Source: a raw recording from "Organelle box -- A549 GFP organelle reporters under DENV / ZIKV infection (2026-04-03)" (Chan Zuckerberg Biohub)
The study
Live human A549 lung adenocarcinoma cells, each well carrying one GFP-tagged organelle marker, were imaged in 3D every 6 h on a spinning-disk confocal in two uninfected replicate wells, one dengue-infected well and one Zika-infected well. The collection allows organelles to be compared with and without infection.

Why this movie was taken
It is one uninfected control field (well A1) of the LAMP1 set, which has 18 control, 8 dengue and 9 Zika fields. Left panel: GFP-tagged LAMP1, a lysosome marker, in grey; maximum projection that may not span the whole cell depth, reduced in size, gamma 0.7, brightest parts may saturate. Right panel: label-free phase of the same field, one plane, reconstructed from brightfield. Scale 0.352 µm per pixel. Only 4 frames, at 0, 6, 12 and 18 h after the first frame; filming began a few hours after virus was added to the infected wells. Contrast is fixed; bleaching, drift and focus are not corrected. Cells can move, divide or detach unseen between frames. Fields of one well may overlap and are not independent replicates. The field was not chosen for what it shows.

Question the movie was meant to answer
In uninfected cells, what do the distribution and brightness of the LAMP1 signal, and the shape, number and position of the cells, look like at each time point, and does anything change over 18 h?

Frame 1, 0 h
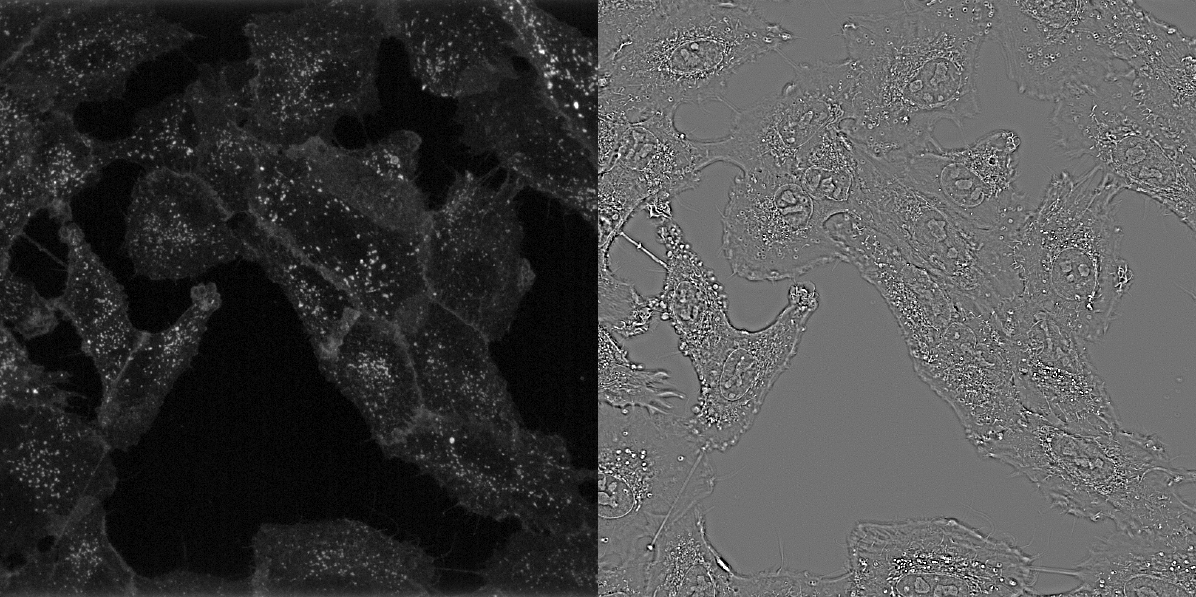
These A549 cells, from a lung epithelial tumour line, carry GFP on LAMP1, a heavily glycosylated protein of the late endosome and lysosome membrane. From other work, new LAMP1 leaves the Golgi and reaches lysosomes directly or by way of the plasma membrane, from which it is endocytosed (PMC13193097). Lysosomes digest endocytosed and autophagic cargo, and motors move them along microtubules between the cell centre and the edge. Dengue and Zika viruses enter through acidifying endosomes and alter autophagy (PMC3206597, PMC6321027), so this uninfected field shows what the compartment does over 18 h without virus.

At 0 h the cells look healthy and subconfluent, well spread around a large open space, with intact nuclei and nucleoli in phase and no clear rounded mitotic cell; almost 30% of the field is bare. Each cell holds many separate LAMP1 puncta, somewhat denser in the central cytoplasm than in the thin margins. Most cells lack a tight perinuclear cluster, but a cell on the right flank of the opening already packs its puncta beside the nucleus. Fainter LAMP1 outlines cell edges and contacts, probably a surface pool, made brighter where membranes overlap or fold in projection. Brightness differs between cells, which could reflect expression or cell thickness. Two elongated cells beside the gap end in lobed, bleb-like knobs, and thin fibres link some neighbours; these suggest retracting or motile ends, but one frame cannot show direction.

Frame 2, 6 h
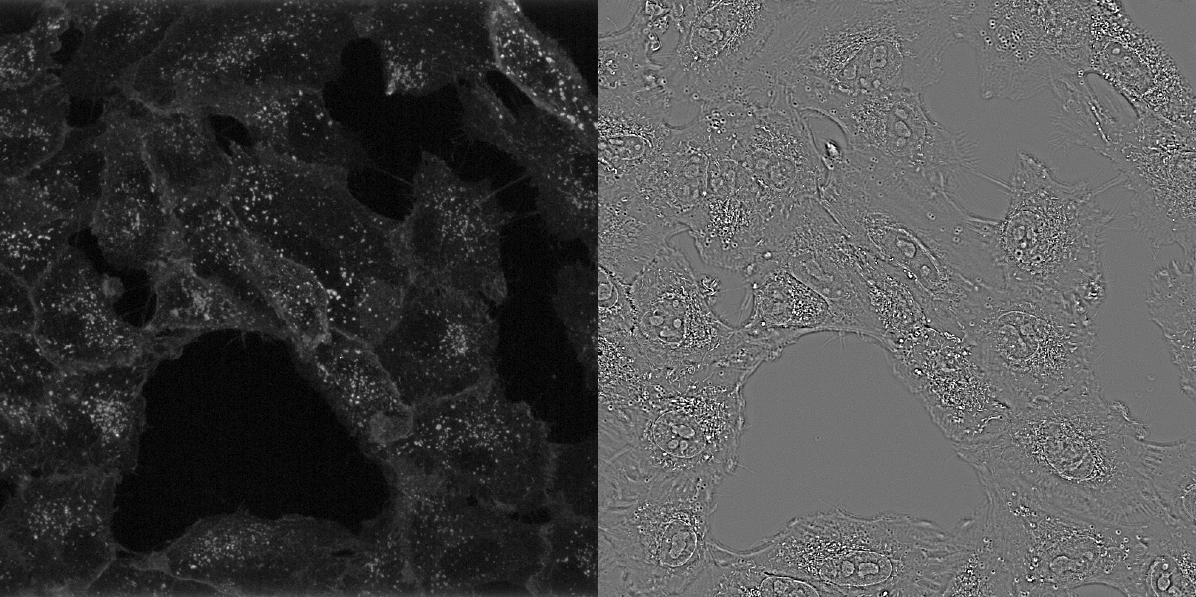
The epithelial cells rearranged by spreading and migrating, while their lysosomes stayed dispersed. Cells on the left now fill most of the space around the two elongated cells, and a bridge of cells closes the top of the central opening, which shrinks from about 7,000 to 4,500 µm². The free edge there is smooth and concave, probably under actomyosin tension between its attachments. On the right, cells narrow the lower gap, while the gap above it widens from about 1,000 to 1,600 µm² as its bordering cells shift. The sheet therefore closes overall, with bare area falling from almost 30% to about 19%, but not evenly. The lobed knob no longer projects into the central opening, yet a similar LAMP1-outlined knob sits on the rim of the small gap beside the bridge. Such lobed ends therefore recur or persist at free edges, and whether this is the same cell cannot be traced across 6 h.

LAMP1 puncta remain discrete, and some cells, including one in the bridge, gather them densely beside the nucleus, as at least one cell already did at 0 h. This could reflect microtubule transport toward the cell centre or cell shape. Faint LAMP1 still marks contacts. Overall brightness is similar, with cell-to-cell differences persisting. No clear mitotic cell is visible, so left-side crowding may be immigration or unseen division.

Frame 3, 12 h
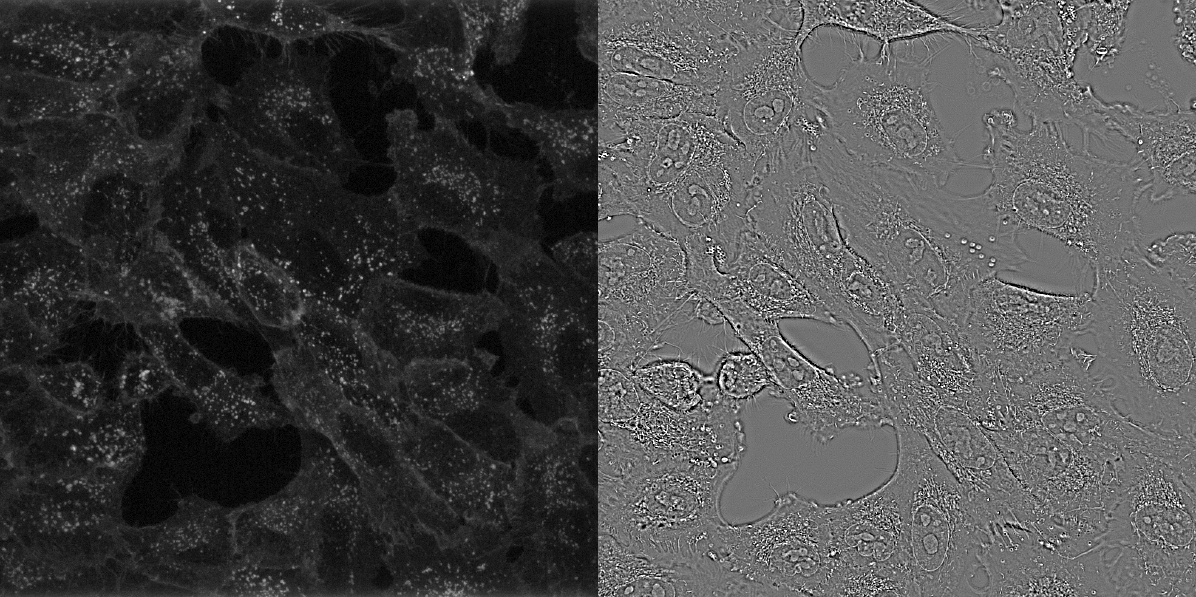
The cells keep closing the gaps by spreading and migrating, and one pair has probably just divided. A cell now extends down from the former bridge into the central opening, splitting it into an upper hole of about 340 µm² and a larger lower one of about 1,500 µm². Cells also fill nearly all of the lower right-hand gap, while gaps persist near the top and new ones open there and between cells on the right that were in contact at 6 h. Bare area halves to about 10%, yet the sheet is still remodelling.

Beside the opening, two small, compact cells are joined by a narrow neck, as expected of daughters in late cytokinesis. Fine LAMP1-marked fibres nearby could be retraction fibres left by mitotic rounding. The division itself fell between frames, so two touching, rounded cells remain possible. Their LAMP1 puncta are clumped, probably because the cells have not respread; in other work both daughters can inherit lysosomes, though human neural stem cells share them unequally (PMC8836802).

Elsewhere puncta stay discrete and scattered. The brightest are about a quarter dimmer than at 0 h, while the diffuse LAMP1 between them is not. Other uninfected fields dim similarly, so this is not peculiar to these cells; bleaching, focus or a real fall in LAMP1 per lysosome could each contribute.

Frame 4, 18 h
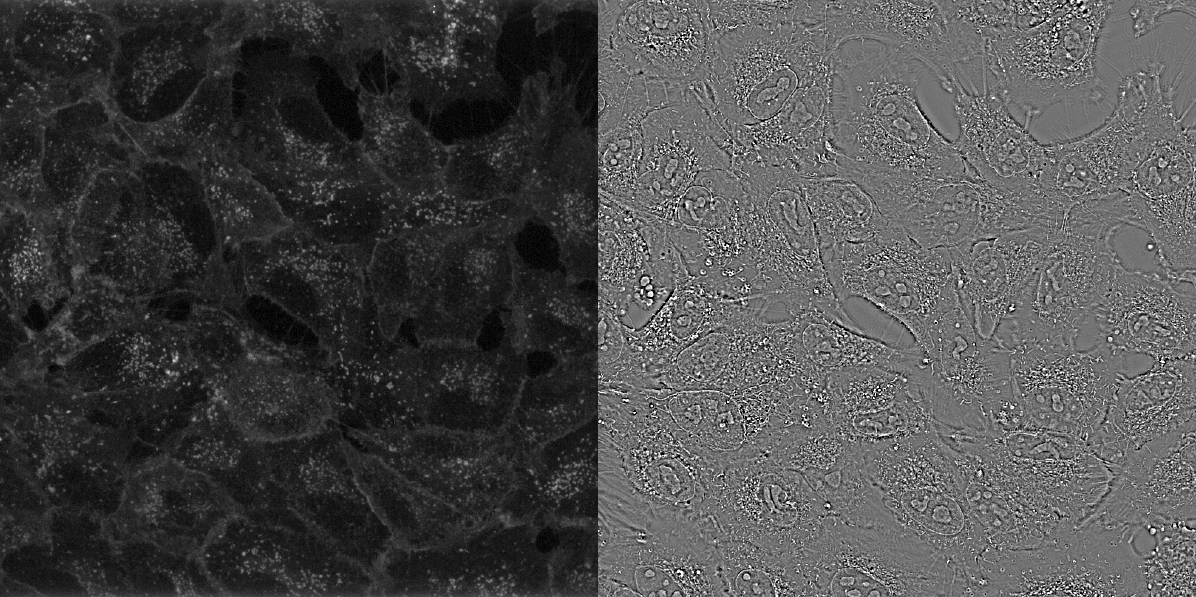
The uninfected cells have nearly closed the sheet: neighbours spread across the large lower opening within this interval, leaving a narrow slit of the upper hole and a few gaps, mainly at the upper right, about 3% of the field in all. More nuclei are packed into the field, roughly 37 against 31 at 12 h, so immigration and division probably both contributed. The compact pair is no longer recognisable and spread cells occupy its place. This fits daughters flattening after cytokinesis, though their identities cannot be traced.

The lysosomes did not visibly redistribute as the cells crowded. Some cells gather LAMP1 puncta beside the nucleus and leave broad margins sparse, but cells like this were present in earlier frames. Relative to the cell area available, puncta are no closer to nuclei than before. The puncta are dimmer again, the brightest now nearly 40% below 0 h, but not smaller or fewer per cell area, and the diffuse LAMP1 has not fallen with them; bleaching or focus could contribute. Faint LAMP1 still traces cell borders. At the rim of a small gap near the left edge, a cluster of phase-bright spheres about 3 µm across lies among faint LAMP1 rings. The cluster resembles the lobed knobs at earlier free edges, so it is probably surface blebs at a cell end, although swollen late endosomes or macropinosomes remain possible. Nuclei remain intact, so neither perinuclear lysosomes nor such spheres need virus.

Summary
LAMP1 lies in the membranes of late endosomes and lysosomes, which motors move along microtubules while they digest endocytosed and autophagic cargo. In these uninfected A549 cells the lysosomes remained discrete puncta throughout, while the epithelial layer closed around them, bare area falling from about 29% to 19%, 10% and 3%. At 0 h spread cells surrounded a large opening, with puncta scattered and only mildly denser near nuclei. By 6 h cells had bridged the top of the opening and narrowed the lower right-hand gap, although the upper right-hand gap widened. By 12 h a cell divided the opening into a small upper and a larger lower hole, most of the lower right-hand space was occupied, and a compact pair joined by a narrow neck was probably finishing division. By 18 h cells covered the lower hole, leaving a slit and a few small gaps, mostly at the upper right. Migration, spreading and probably division all contributed. As the cells crowded, their puncta dimmed but did not shift measurably toward the nucleus. Faint LAMP1 marked cell borders throughout, probably a surface pool.

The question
The movie answers partly. All four frames show discrete LAMP1 puncta, faint borders and marked cell-to-cell brightness differences. Some cells hold puncta beside the nucleus at every time point, and puncta-to-nucleus distance, allowing for cell area and using nuclei marked by eye, shows no trend. The brightest puncta are about 26% dimmer at 12 h and 38% at 18 h, while their size, number per cell area and the diffuse signal hardly change. Three other uninfected fields dim similarly, but bleaching or focus could explain that, so a change in LAMP1 amount is not established. Phase clearly shows cells filling the gaps and more nuclei, roughly 22 at 0 h and 37 at 18 h, with no widespread rounding or death. Six-hour gaps prevent tracing of individuals or separating division from immigration. One field cannot represent all controls or show a virus effect.

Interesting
1. LAMP1 puncta dim over 18 h while the diffuse, probably partly surface, LAMP1 does not, here and in three other control fields from two wells. Bleaching of a long-lived lysosomal pool, focus, or less LAMP1 per lysosome could cause this. I am sure of the pattern, unsure of the cause. Image parallel wells only at 0 and 18 h to remove bleaching, and measure LAMP1 by antibody. Any infected-cell dimming must be judged against this control trend.

2. Smooth, concave edges border the openings at 6 and 12 h, while fine LAMP1-marked fibres cross gaps in every frame. Tensioned actomyosin edges and retraction fibres may coexist with crawling during closure. The shapes are clear; the mechanism is a guess. Image actin and myosin every few minutes, with and without myosin inhibition.

3. Lobed, LAMP1-outlined knobs sit at free cell ends at 0 and 6 h, and a cluster of phase-bright spheres with faint LAMP1 rings lies at a gap rim at 18 h. These are probably blebs at retracting or motile ends, though the spheres could be swollen endosomes or macropinosomes. Confidence in the identity is low. Test with a membrane dye, dextran uptake, an acidity dye and z-stacks every minute, and count them in control and infected wells.

